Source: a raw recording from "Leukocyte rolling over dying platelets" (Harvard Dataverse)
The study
Leukocytes are perfused through flow chambers over surface-bound platelets, at flow rates giving different shear rates, to compare dying with healthy platelet layers and assess binding kinetics and interaction strength. Species, leukocyte subtype, dye and platelet treatment are not recorded.

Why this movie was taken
It is recording 5 of 8 made in sequence in one 300 µm wide channel with shear stepped up (100, 100, 300, 300, 300, 600, 1800, 1800 per second), starting 18 min after the first; this one is at 300 per second. The file is labelled 'spread', taken to mean spread platelets and probably the healthy condition, though this is not stated. Notes list 100 µg/ml fibrinogen, presumably the coating. Grey is TRITC fluorescence, inferred to show labelled leukocytes; platelets are not visible in this channel. Flow is inferred to run bottom to top. Single panel, 40x, 0.425 µm per pixel, field 218 x 166 µm. 301 frames over 299.4 s, 1 s apart (first interval 0.5 s). Exposure is 80 ms, so free-flowing cells can appear as streaks. Flow onset time is unknown. All frames are kept, downscaled, at one fixed contrast (gamma 0.75). The recording was not selected for its content and may be uneventful.

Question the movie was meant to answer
How do leukocytes behave over this platelet surface at a shear rate of 300 per second, and does any interaction change over the five minutes?

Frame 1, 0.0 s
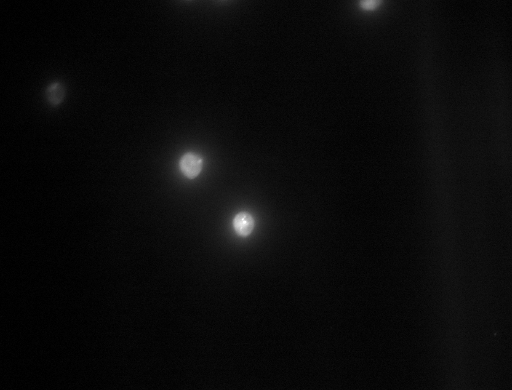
Leukocytes are being perfused over a surface of platelets, probably spread on fibrinogen, that stands in for an injured vessel wall. In other work, activated platelets display P-selectin, which binds leukocyte PSGL-1 (PMC3675111) through fast-forming, fast-breaking bonds. These let a cell tether and roll, and chemokine or selectin signals can then activate the integrin Mac-1, which grips platelet GPIbα (PMC5477519) or bound fibrinogen and arrests the cell. Flow delivers cells but also loads every bond, so the experiment asks whether leukocytes roll, stick or detach at 300 per second. The platelets are not visible here, so their role must be inferred from how the cells move.

At the start, at least four labelled leukocytes are in view, two of them whole and bright, one dim, and one cut off at the upstream or downstream edge (downstream, if flow is as inferred). Each whole cell is compact, roughly 9–11 µm across, and one shows sharp internal puncta. A faint streak runs the length of the field along the flow axis, probably an unbound cell crossing it within the 80 ms exposure, so flow is already on. Even near the wall a free cell should smear over tens of micrometres, so the sharp cells are probably already held or rolling slowly. One frame cannot separate the two, nor show whether they bound during earlier recordings. The dim cell may carry less dye or lie slightly out of focus.

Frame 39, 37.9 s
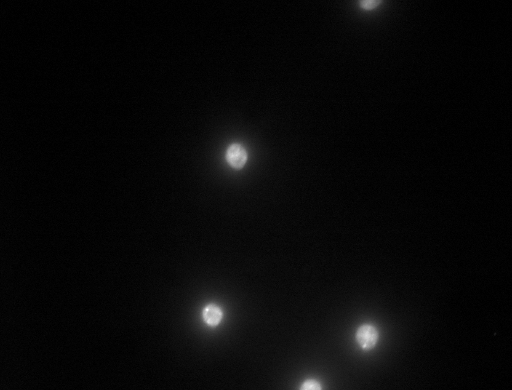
The leukocytes are rolling, which settles the earlier uncertainty. Three cells visible at the start move in the inferred flow direction, and two have left downstream by 25 s. Replacements enter already rolling, so they tethered upstream. They average roughly 0.5–3 µm/s, with one-second surges of 4–9 µm/s, a hundred or more times slower than free cells would move, so short-lived bonds are repeatedly forming in front and breaking behind; P-selectin–PSGL-1 is the likely pair.

Speed varies between cells and within each one. The punctate cell advances only about 0.5 µm/s until 25 s, then makes a faster advance, up to 2 µm/s. While slow, it becomes teardrop-shaped with a drawn-out upstream end, and it rounds up as it speeds on. Probably a strong rear attachment, perhaps a membrane tether, held it and then let go. Its puncta shift toward the trailing side, consistent with rotation.

The cell at the downstream edge never moves, so it is firmly arrested, possibly through Mac-1.

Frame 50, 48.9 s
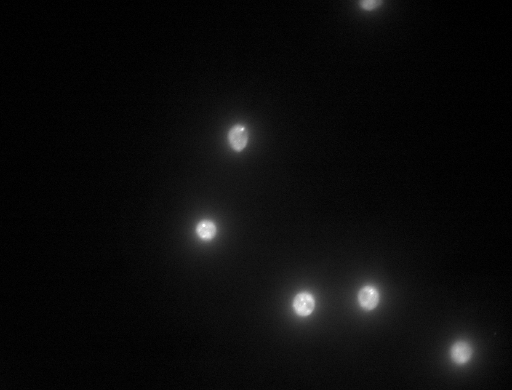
The leukocytes keep rolling, but in stop-and-go fashion, as expected when a few short-lived bonds hold each cell. The smaller left-hand cell covers about 36 µm in 11 s, including about 13 µm between 41.9 and 43.9 s, with slower spells of 1.5–2 µm/s on either side. Each spurt probably follows the loss of load-bearing rear bonds before new ones take over. Its internal puncta are repeatedly rearranged, supporting rotation rather than sliding.

The leading roller averages only about 0.7 µm/s and stretches along the flow, its narrower end upstream. This again links slow travel with a strong rear hold, though cell-to-cell differences in ligand or patchy platelets could also set the pace. Its neighbour to the right averages 1.5 µm/s.

Two cells enter from upstream in quick moves of roughly 6–10 µm/s. One then slows to about 2 µm/s. No roller arrests or detaches in view, and the downstream-edge cell stays fixed.

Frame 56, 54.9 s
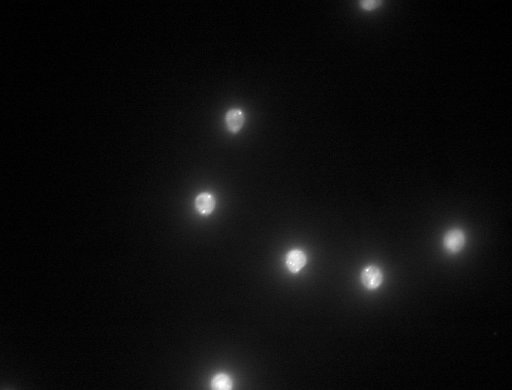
The leukocytes keep rolling on short-lived bonds, and their speeds now differ widely under the same flow. The right-hand cell covers about 48 µm, slowing to roughly 3–4 µm/s and then jumping about 17 µm between 52.9 and 53.9 s. That peak exceeds the earlier range but remains far below free-flow speed. It probably lost nearly all its load-bearing bonds, then was recaught, dropping to about 8 µm/s.

The middle cell quickens from about 1 to 3–5 µm/s and overtakes its neighbour, which holds near 1.5 µm/s. The two drift slightly sideways in opposite directions, so local bond placement probably steers them. The middle cell's outline becomes uneven, with a small upstream point at the end, possibly a membrane tether. Since it is moving fast, a pointed rear does not by itself mean slow rolling.

The left-hand cell slows from about 5 to 1 µm/s, while the leader speeds up modestly. Another leukocyte enters from upstream. The downstream-edge cell stays arrested, and no roller stops or detaches.

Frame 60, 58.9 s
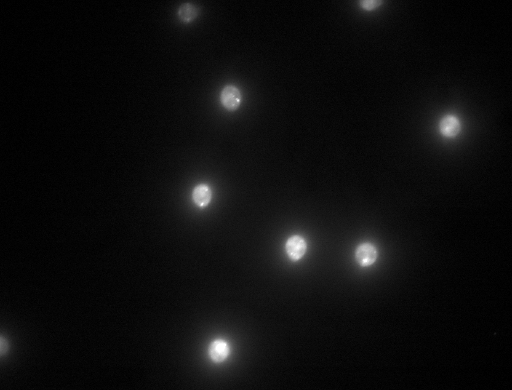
The platelet layer now holds one leukocyte so weakly that it probably breaks free. A dim, punctate cell enters beside the bright upstream roller, moves about 2 µm, jumps about 18 µm past it, and is gone from that spot a second later. A similar dim cell then appears unsmeared near the downstream edge, about 140 µm on. If it is the same cell, it must have detached briefly and been recaught, because rolling here is far slower. The two cells' closeness also allows leukocyte–leukocyte tethering, but this is a guess.

The right-hand cell rolls at a steady 12 µm/s or so while its puncta rearrange, so the earlier recapture only slowed it. Its few bonds probably turn over quickly without a strong rear hold.

The leader's pointed rear rounds up as it hops about 6 µm, then it slows to 1 µm/s, consistent with tether release and fresh bonding. The middle cell slows to 1.3 µm/s, while its neighbour advances in a 5–6 µm hop between slower spells. The downstream-edge cell stays arrested.

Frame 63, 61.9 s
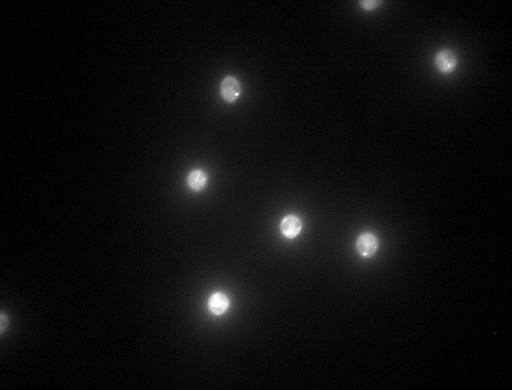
Each leukocyte keeps its own rolling pace under the same flow, which suggests that bond number and turnover differ from cell to cell. The right-hand cell still rolls fast, at 8–10 µm/s, down from about 12. The bright upstream cell slows gradually from about 7.5 to 6 µm/s. Its bright internal patch passes from front to rear and then lies forward again over 20 µm of travel, so it turns as it travels rather than simply sliding.

The left-hand cell behind the leader creeps about 1 µm/s with a narrow, punctate rear. It then hops 4–5 µm and rounds up by 61.9 s, so a rear hold probably let go. The leader, at about 1.2 µm/s, lengthens along the flow, as expected if rear bonds still bear load.

The dim cell leaves downstream within a second, covering at least 10 µm, so any recapture after its earlier jump was not a firm arrest. The downstream-edge cell remains fixed, and no roller arrests.

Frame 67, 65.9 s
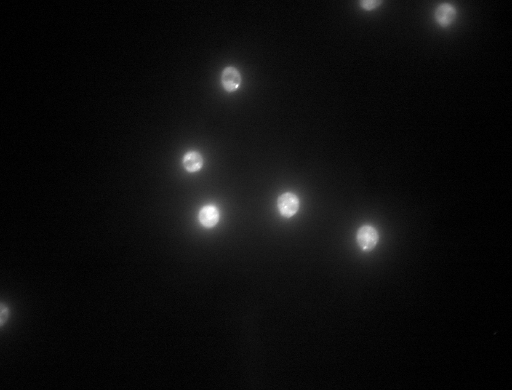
The bright upstream leukocyte is losing its hold step by step: it rolls about 2 µm in the first second, then 6, 13 and 17 µm. This progressive speeding, rather than one jump and recapture, suggests that each lost bond shifts load onto the rest, though it may instead be crossing platelets with less P-selectin. It stays bound and turning: its bright patch goes from front to rear and forward again over the last 29 µm, which supports rolling, though so few views cannot exclude some slip.

The right-hand cell regains grip, falling from 8–10 to an uneven 3–7 µm/s. The middle cell hops about 4 µm between slower spells near 1.5 µm/s, while its right neighbour, still elongated, creeps steadily below 1 µm/s. The left-hand cell now averages 2 µm/s and stays round; the leader remains near 1 µm/s.

No roller arrests or detaches, and the downstream-edge cell stays fixed. Changing speeds in opposite directions argue for local bonding, not a shared flow change.

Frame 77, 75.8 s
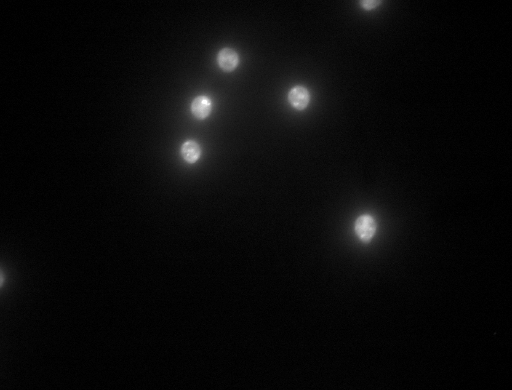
The bright upstream leukocyte regains its grip: instead of detaching, it alternates between about 1 and 9 µm/s, ending near 4 µm/s. New bonds probably formed fast enough to halt its runaway load shift. Its bright patch goes from front to rear and forward again over about 34 µm, somewhat more than one circumference, as in rolling with some slip or brief skips.

It overtakes the left-hand cell at apparent contact around 69.9–72.9 s, stepping about 3 µm sideways and then drifting back. It keeps rolling at about 6 µm/s, and its neighbour holds near 0.4 µm/s, a slowdown begun before contact. So they show no lasting adhesion to each other, and the bump frees neither from the platelets.

The middle cell quickens to about 4.6 µm/s on average and reaches 7. Its right neighbour, still elongated with puncta at its upstream end, averages only 0.4 µm/s, near arrest but still moving. The leader rounds up at 0.9 µm/s without a clear hop, so rounding need not mean abrupt tether release. The right-hand cell leaves downstream; the edge cell stays arrested.

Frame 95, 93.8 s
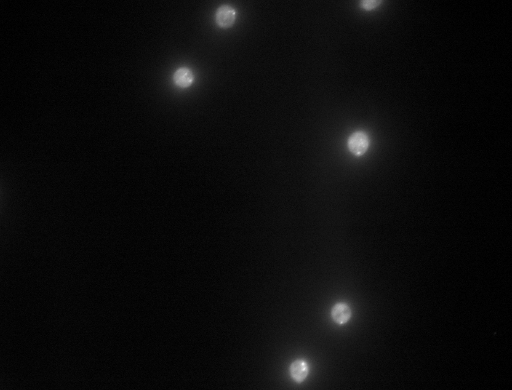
The elongated leukocyte probably loses its strong rear hold. Through 87.8 s it only creeps, quickening from about 0.3 to 0.9 µm/s, with a teardrop tail pointing upstream. It then covers some 23 µm by 90.8 s, appears round, and slows again to about 2 µm/s. Its bright patch moves from front to rear during the hop, consistent with rolling. This fits gradual peeling of a few loaded rear bonds or a membrane tether, then recapture by fresh ones. Near-arrest here was therefore reversible, with no sign of firm integrin adhesion.

The leader and left-hand cell also quicken around 84.8–87.8 s, to about 2 and 3 µm/s. Both slow to about 1 µm/s during the elongated cell's hop, arguing against a shared flow surge.

The middle cell leaps 13 µm between 76.8 and 77.8 s. The bright cell passes the leader without apparent contact; both it and the middle cell slow to about 2 µm/s before leaving downstream. Two more leukocytes enter already rolling at roughly 2–4 µm/s, so the platelets still capture cells upstream. The edge cell remains arrested.

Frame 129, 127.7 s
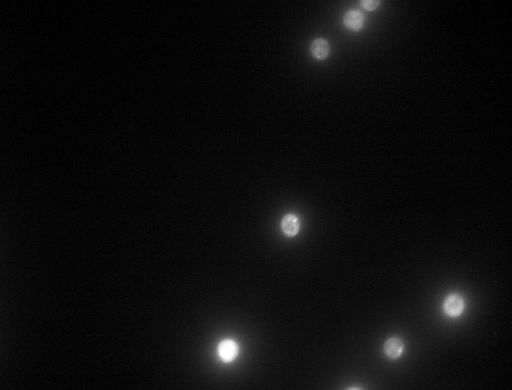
The platelets keep supporting reversible rolling rather than recruiting more leukocytes to firm arrest. The formerly elongated cell, probably recaught after its last hop, again creeps at about 1 µm/s and appears stretched along the flow. It then covers about 23 µm between 104.8 and 110.8 s, rounds up and drops back to about 1 µm/s. Repeating this cycle farther along suggests that a rear hold re-forms and fails again, so the cell's own ligands probably matter as well as any platelet patch.

The next cell upstream averages 5.5 µm/s, then 2–4, and closes much of the gap. The other upstream roller mostly keeps to 1–3 µm/s but spurts to about 6 µm/s at 104.8 s and 7 at 114.8 s, its puncta rearranging. The leader and left-hand cell leave downstream.

After roughly 20 s without an arrival, four leukocytes enter from 116.8 s; the first two roll at about 2 and 4 µm/s, so supply is irregular but capture persists. One is exceptionally bright but similar in size, probably from heavier dye loading. The once-elongated cell now apparently touches the arrested edge cell; whether they adhere cannot yet be judged.

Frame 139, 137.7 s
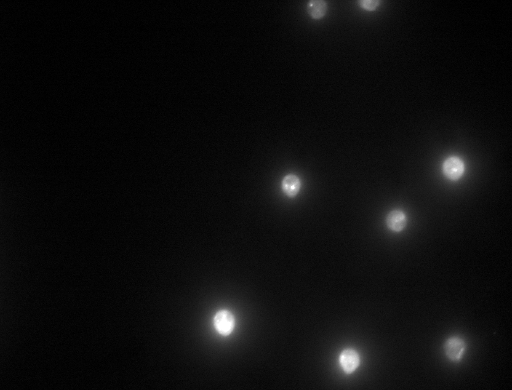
The platelets are still supporting reversible rolling. The question of contact with the arrested cell is now answered: the once-elongated leukocyte moves on at about 4 µm/s, veers slightly away and leaves downstream by 130.7 s, while the edge cell stays fixed. Neither captures the other for long, and the bump does not dislodge the arrested cell.

The two right-hand cells surge at different times. The left of the pair reaches about 13 µm/s between 129.7 and 130.7 s, then falls back to 3–4 µm/s, while its neighbour is still near 2 µm/s. That neighbour later peaks near 14 µm/s and overtakes it without contact. Under shared flow, this again points to local loss and re-formation of bonds.

The exceptionally bright cell slows from 2 to 0.7 µm/s and lengthens along the flow. The cell entering beside it creeps at about 1.5 µm/s and develops a narrow upstream end, so rear bonds probably carry the load in both. The central cell quickens to nearly 3 µm/s as its puncta shift rearward, consistent with rotation. Another leukocyte enters at about 7 µm/s; none newly arrests.

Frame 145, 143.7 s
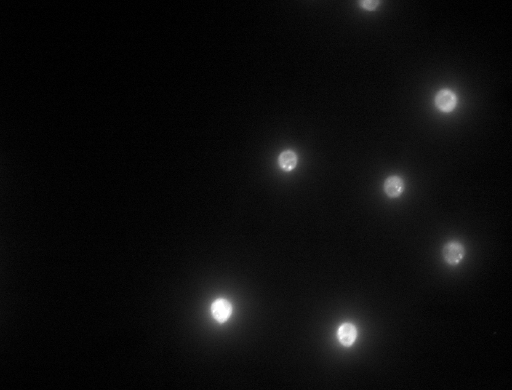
The leukocytes keep rolling, and their holds are renewed before any of them stops or is lost from the surface. The dim newcomer on the right shows this best: it rolls at about 6 µm/s, surges to 11, is checked to below 3, then climbs over three seconds to nearly 10. New bonds probably caught it, then failed progressively. The cell ahead rises and falls more gently, 4 to 7 to about 3 µm/s.

The middle-right cell drops from nearly 5 to about 1 µm/s just as the cell ahead peaks, so local bonds, not flow, set these changes. Its puncta pass from front toward rear. The central cell slows below 2 µm/s, its puncta reaching the rear and then edging inward over 11 µm, consistent with rotation.

The exceptionally bright cell creeps at 0.8 µm/s, still tapered upstream. Its neighbour holds near 1.7 µm/s, then quickens as its rear blunts, probably easing a rear hold. One roller leaves downstream; the edge cell stays arrested. A faint streak near the downstream right at 140.7 s may be an unbound cell, far faster than any roller.

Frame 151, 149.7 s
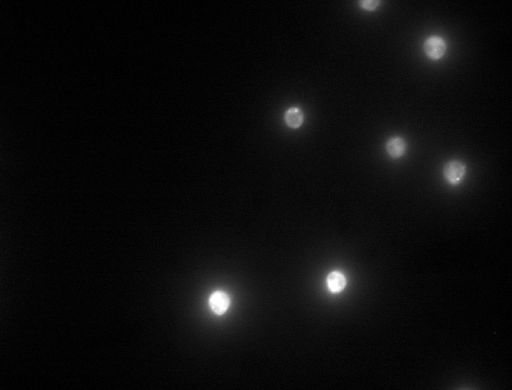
The platelets rein in the dim right-hand leukocyte without arresting it. Its climb continues to about 13 µm/s, then it slows stepwise through 10 to 2–4 µm/s, probably because new bonds formed before its remaining holds failed. Its puncta shift from front toward rear as it slows, so it still turns. The pair stays separate, because the middle-right cell moves off: it drops from 3.5 to below 1 µm/s for three seconds, then hops about 7 µm.

The central cell and the exceptionally bright cell's neighbour also speed up in that last second, to about 6 µm/s each. A flow pulse could link them, but the other rollers do not quicken, so coincident bond loss is more likely. The central cell's puncta pass from rear to front over 18 µm, consistent with rotation.

The neighbour averages nearly 4 µm/s, its tapered rear persisting through its first hop. The exceptionally bright cell slows to 0.6 µm/s, still creeping rather than arrested. The edge cell stays fixed, and another leukocyte reaches the upstream edge.

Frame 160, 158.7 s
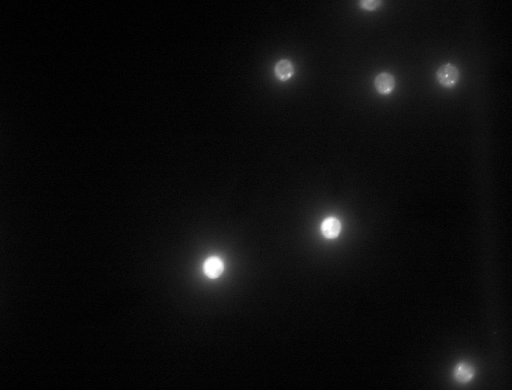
The platelets still hold every roller by renewable bonds, and even the slowest now loosens. The exceptionally bright leukocyte creeps at about 0.5–1 µm/s until 153.7 s with its rear tapered, then quickens to 2–3 µm/s and rounds up, probably as a rear hold eases. Its earlier near-arrest was therefore reversible. Its neighbour repeats the cycle: it slows from about 4 to 1 µm/s, draws out a pointed upstream end, then rounds up as it regains 4 µm/s.

The dim right-hand cell hops about 14 µm in one second, then falls back to 2–4 µm/s. During that hop, the bright cell's neighbour, the middle-right cell and the roller leaving downstream all move at only about 1 µm/s, so a flow surge is unlikely. The central cell's puncta pass from front to rear, consistent with rotation. The newcomer rolls at about 1–3 µm/s, and the edge cell stays arrested.

At 158.7 s a faint, blurred streak spans the field, probably an unbound cell above the focal plane. If so, it travels at least 2 mm/s, hundreds of times faster than most rollers.

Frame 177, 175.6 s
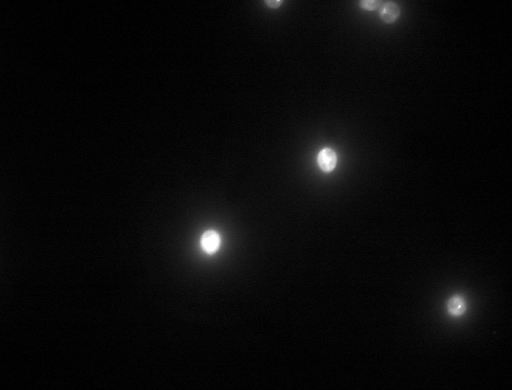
The platelets slow most of these leukocytes but capture no new one. The exceptionally bright cell's neighbour shows a gradual gain of grip: it slows unevenly from about 3 to 0.6 µm/s and lengthens along the flow, probably because bonds accumulate faster than rear ones break. The exceptionally bright cell returns to 0.2–0.7 µm/s, slightly stretched, then quickens to nearly 2 µm/s, so its hold tightens and eases again.

The middle-right leukocyte rolls at up to about 6 µm/s at 164.7 s, has already slowed to about 1 µm/s as it reaches the arrested edge cell around 168 s, and then averages 0.7, shifting 2–3 µm sideways while still edging forward. Platelet bonds probably slowed it first; the arrested cell may then block its path or deflect the local flow. Leukocyte–leukocyte adhesion through PSGL-1 and L-selectin is possible, but unproven until it leaves or stops. The edge cell is not displaced.

The right-hand cell accelerates from 2 to about 11 µm/s and leaves downstream. The central cell and upstream roller mostly keep to roughly 1–2.5 µm/s, the latter with one hop near 5 µm/s, and no new leukocyte appears.

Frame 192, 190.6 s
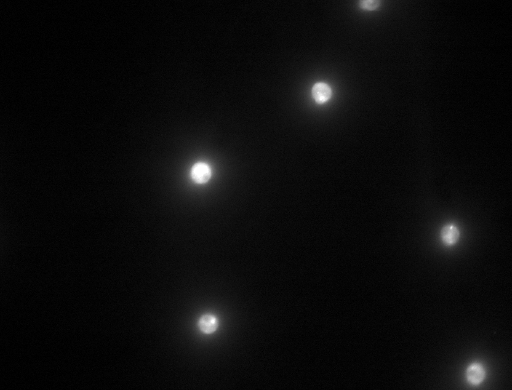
The platelets let go of the slow leukocytes one at a time, and resupply resumes. The exceptionally bright cell covers about 13 µm by 177.6 s while its neighbours creep near 1 µm/s. It then tightens to about 0.4 µm/s, stretching slightly, before rounding up near 2 µm/s. Its neighbour holds at 0.7–0.9 µm/s with a pointed upstream end until 183.6 s, then hops about 7 µm and rounds up, probably as a rear bond or membrane tether fails. The right-hand roller quickens more gradually, from about 1 to 3.6 µm/s, its puncta repositioning as in rotation. All three end faster; a small flow rise could contribute, but their staggered onsets favour local bond loss.

The cell touching the arrested one edges out of view by 185.6 s, leaving it fixed, so any leukocyte–leukocyte adhesion was weak; obstruction suffices. The central cell also leaves. Two leukocytes enter, one rolling at about 8 µm/s, and faint streaks suggest unbound cells passing above.

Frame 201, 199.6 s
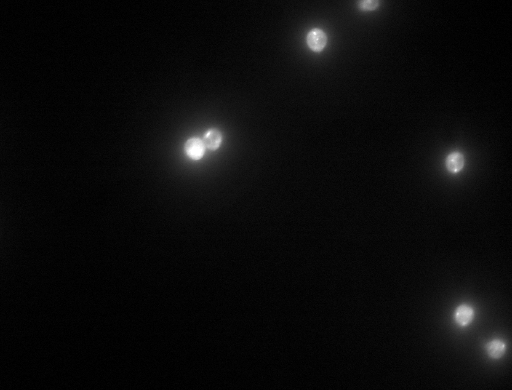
The fast left-hand leukocyte overtakes the exceptionally bright one, and neither bump nor contact frees either from the platelets. The faster cell moves about 6 µm in the second to 194.6 s and 24 µm in the next, then is checked to 4 µm/s before touching; it probably lost nearly all its load-bearing bonds before new platelet bonds caught it. Its puncta rearrange as in rotation. By 197.6 s it sits directly behind the bright cell; two seconds later it has moved about 6 µm sideways and is ahead, still in apparent contact. It keeps averaging nearly 8 µm/s, suggesting deflection around an obstacle, but separation must be seen to exclude weak leukocyte–leukocyte adhesion.

The bright cell was already slowing, from about 2 to 0.5 µm/s, and stays below 1 µm/s through the contact. Its downstream neighbour falls from 4 to 0.9 µm/s as its upstream end narrows, consistent with a rear hold re-forming, then recovers to 2.4. The right-hand rollers also dip and recover; a small flow dip may contribute, but a newcomer quickens to 5 µm/s meanwhile. The edge cell stays arrested.

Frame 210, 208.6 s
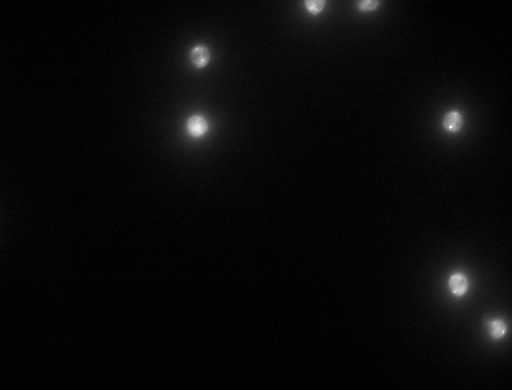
The platelets quickly separate the touching pair. The faster left-hand leukocyte moves off at about 5 µm/s and is clear of the exceptionally bright cell by 201.6 s, so their contact was an obstruction or at most a weak adhesion. It also drifts about 4 µm sideways, back in front of the bright cell, as after deflection around an obstacle. Its bright puncta pass from front to rear over about 11 µm, consistent with rotation. It then slows to about 1 µm/s by the end, probably as fresh platelet bonds accumulate. The bright cell, still round, quickens only slightly, to 1–1.5 µm/s.

The right-hand cell instead rises from about 0.5 to 3 µm/s while the faster left-hand cell is slowing, which favours local bonding over a shared flow change. The cell upstream of it drops from 3 to about 1 µm/s, and the lowest roller averages 0.9 µm/s with an uneven outline, perhaps an attached fragment or surface protrusion. The leading roller slows as it reaches the downstream edge, well clear of the arrested cell. No roller arrests and no newcomer arrives.

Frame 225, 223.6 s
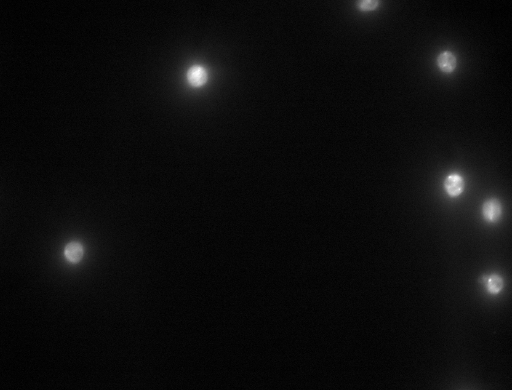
Two freshly arriving leukocytes roll much faster than the established ones, so the same platelets and flow still give very different grips. The dim left newcomer enters by 218.6 s and averages about 11, then 13 µm/s; the right one averages about 13, then 11. The older right-hand and exceptionally bright cells mostly keep to 1–3 µm/s. The newcomers may carry fewer ligands or have not yet built up bonds; a flow surge would have quickened the others too.

The right newcomer passes the uneven-edged cell and is already clear of it by 221.6 s, so neither captures the other. That slower cell's protrusion stays on its flank over about 19 µm of travel, as expected if it lies near the rotation axis and so does not strongly impede rolling.

The middle right-hand cell surges to about 6 µm/s, then settles near 2–3 as its puncta rearrange. The faster left-hand cell quickens again, leaving by 213.6 s. The edge cell stays arrested, and faint streaks suggest unbound cells still passing.

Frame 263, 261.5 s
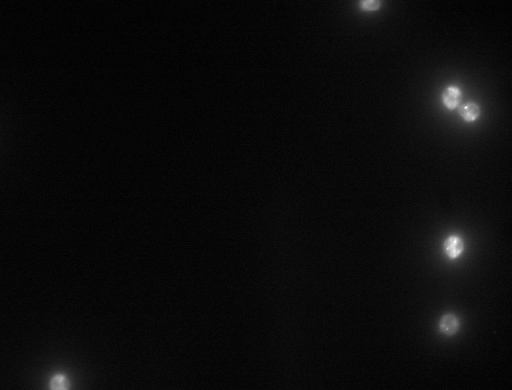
One leukocyte all but loses the platelets and is recaught, then catches up with a slower neighbour. The uneven-edged cell mostly creeps at 0.2–3 µm/s until 249.5 s, then covers about 25 µm in one second, rounds up and slows to about 2 µm/s. It probably lost nearly all its load-bearing bonds before new ones held. The middle right-hand cell keeps to about 2 µm/s in that second, so a flow surge is unlikely. The follower rolls on into apparent contact by about 255.5 s, but its neighbour isn't pushed along and mostly moves below 1 µm/s. Contact persists to the end, so obstruction is likely; weak leukocyte–leukocyte adhesion is possible until they part.

Before its hop the uneven-edged cell drifts about 11 µm sideways, and its projection swings from flank to rear by 236.5 s, to the other flank by 242.5 s and then forward. If it is the same projection, the cell pivots, perhaps on off-centre bonds.

The two fast newcomers leave without settling, averaging 6–13 µm/s, and the exceptionally bright cell leaves by 242.5 s near 2 µm/s. Three more arrive: a bright one from about 226 s, creeping at 1–2 µm/s, and by 255.5 s one rolling at about 4 µm/s and one much slower. Only the edge cell is arrested.

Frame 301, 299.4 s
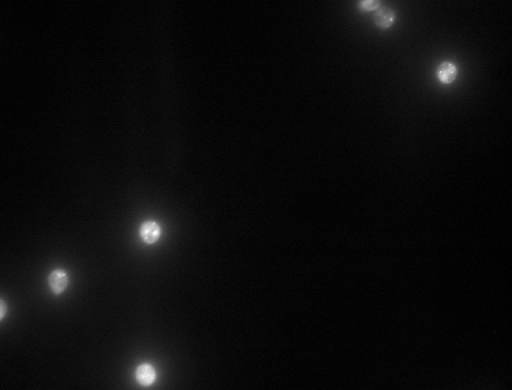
The platelets end the recording as they began, capturing leukocytes into rolling but bringing no roller in view to firm arrest. The touching pair draws apart by 265.5 s, meets again, and separates for good by 274.4 s as the uneven-edged follower, at 3–4 µm/s, passes its neighbour. Their contact was therefore obstruction, or at most weak adhesion.

The dim right-hand cell reaches the bright one at 265.5 s, and the bright cell then makes about 13 µm in two seconds; the bump may have helped break its bonds, though coincidence is possible. The dim cell squeezes past after a second contact at 268.5–272.5 s. It then nearly stops: from 277.4 to 282.4 s a bright punctum stays fixed on the surface while the cell body edges up to 3 µm ahead of it. At 283.4 s the punctum is gone from the rear and the cell runs on at 5 µm/s for three seconds. This is the clearest sign here of a loaded rear tether, or anchored fragment, giving way.

The bright cell falls below 0.5 µm/s, then recovers. The left-hand cell quickens from 0.5 to 1.8 µm/s, then slows and tapers upstream. Four leukocytes arrive, so capture persists. One travels about 44 µm in the second to 290.4 s, then averages about 12 µm/s and finally reaches the still-fixed edge cell; the movie ends before adhesion can be judged. Over five minutes, individual grips fluctuate without an evident overall shift toward arrest.

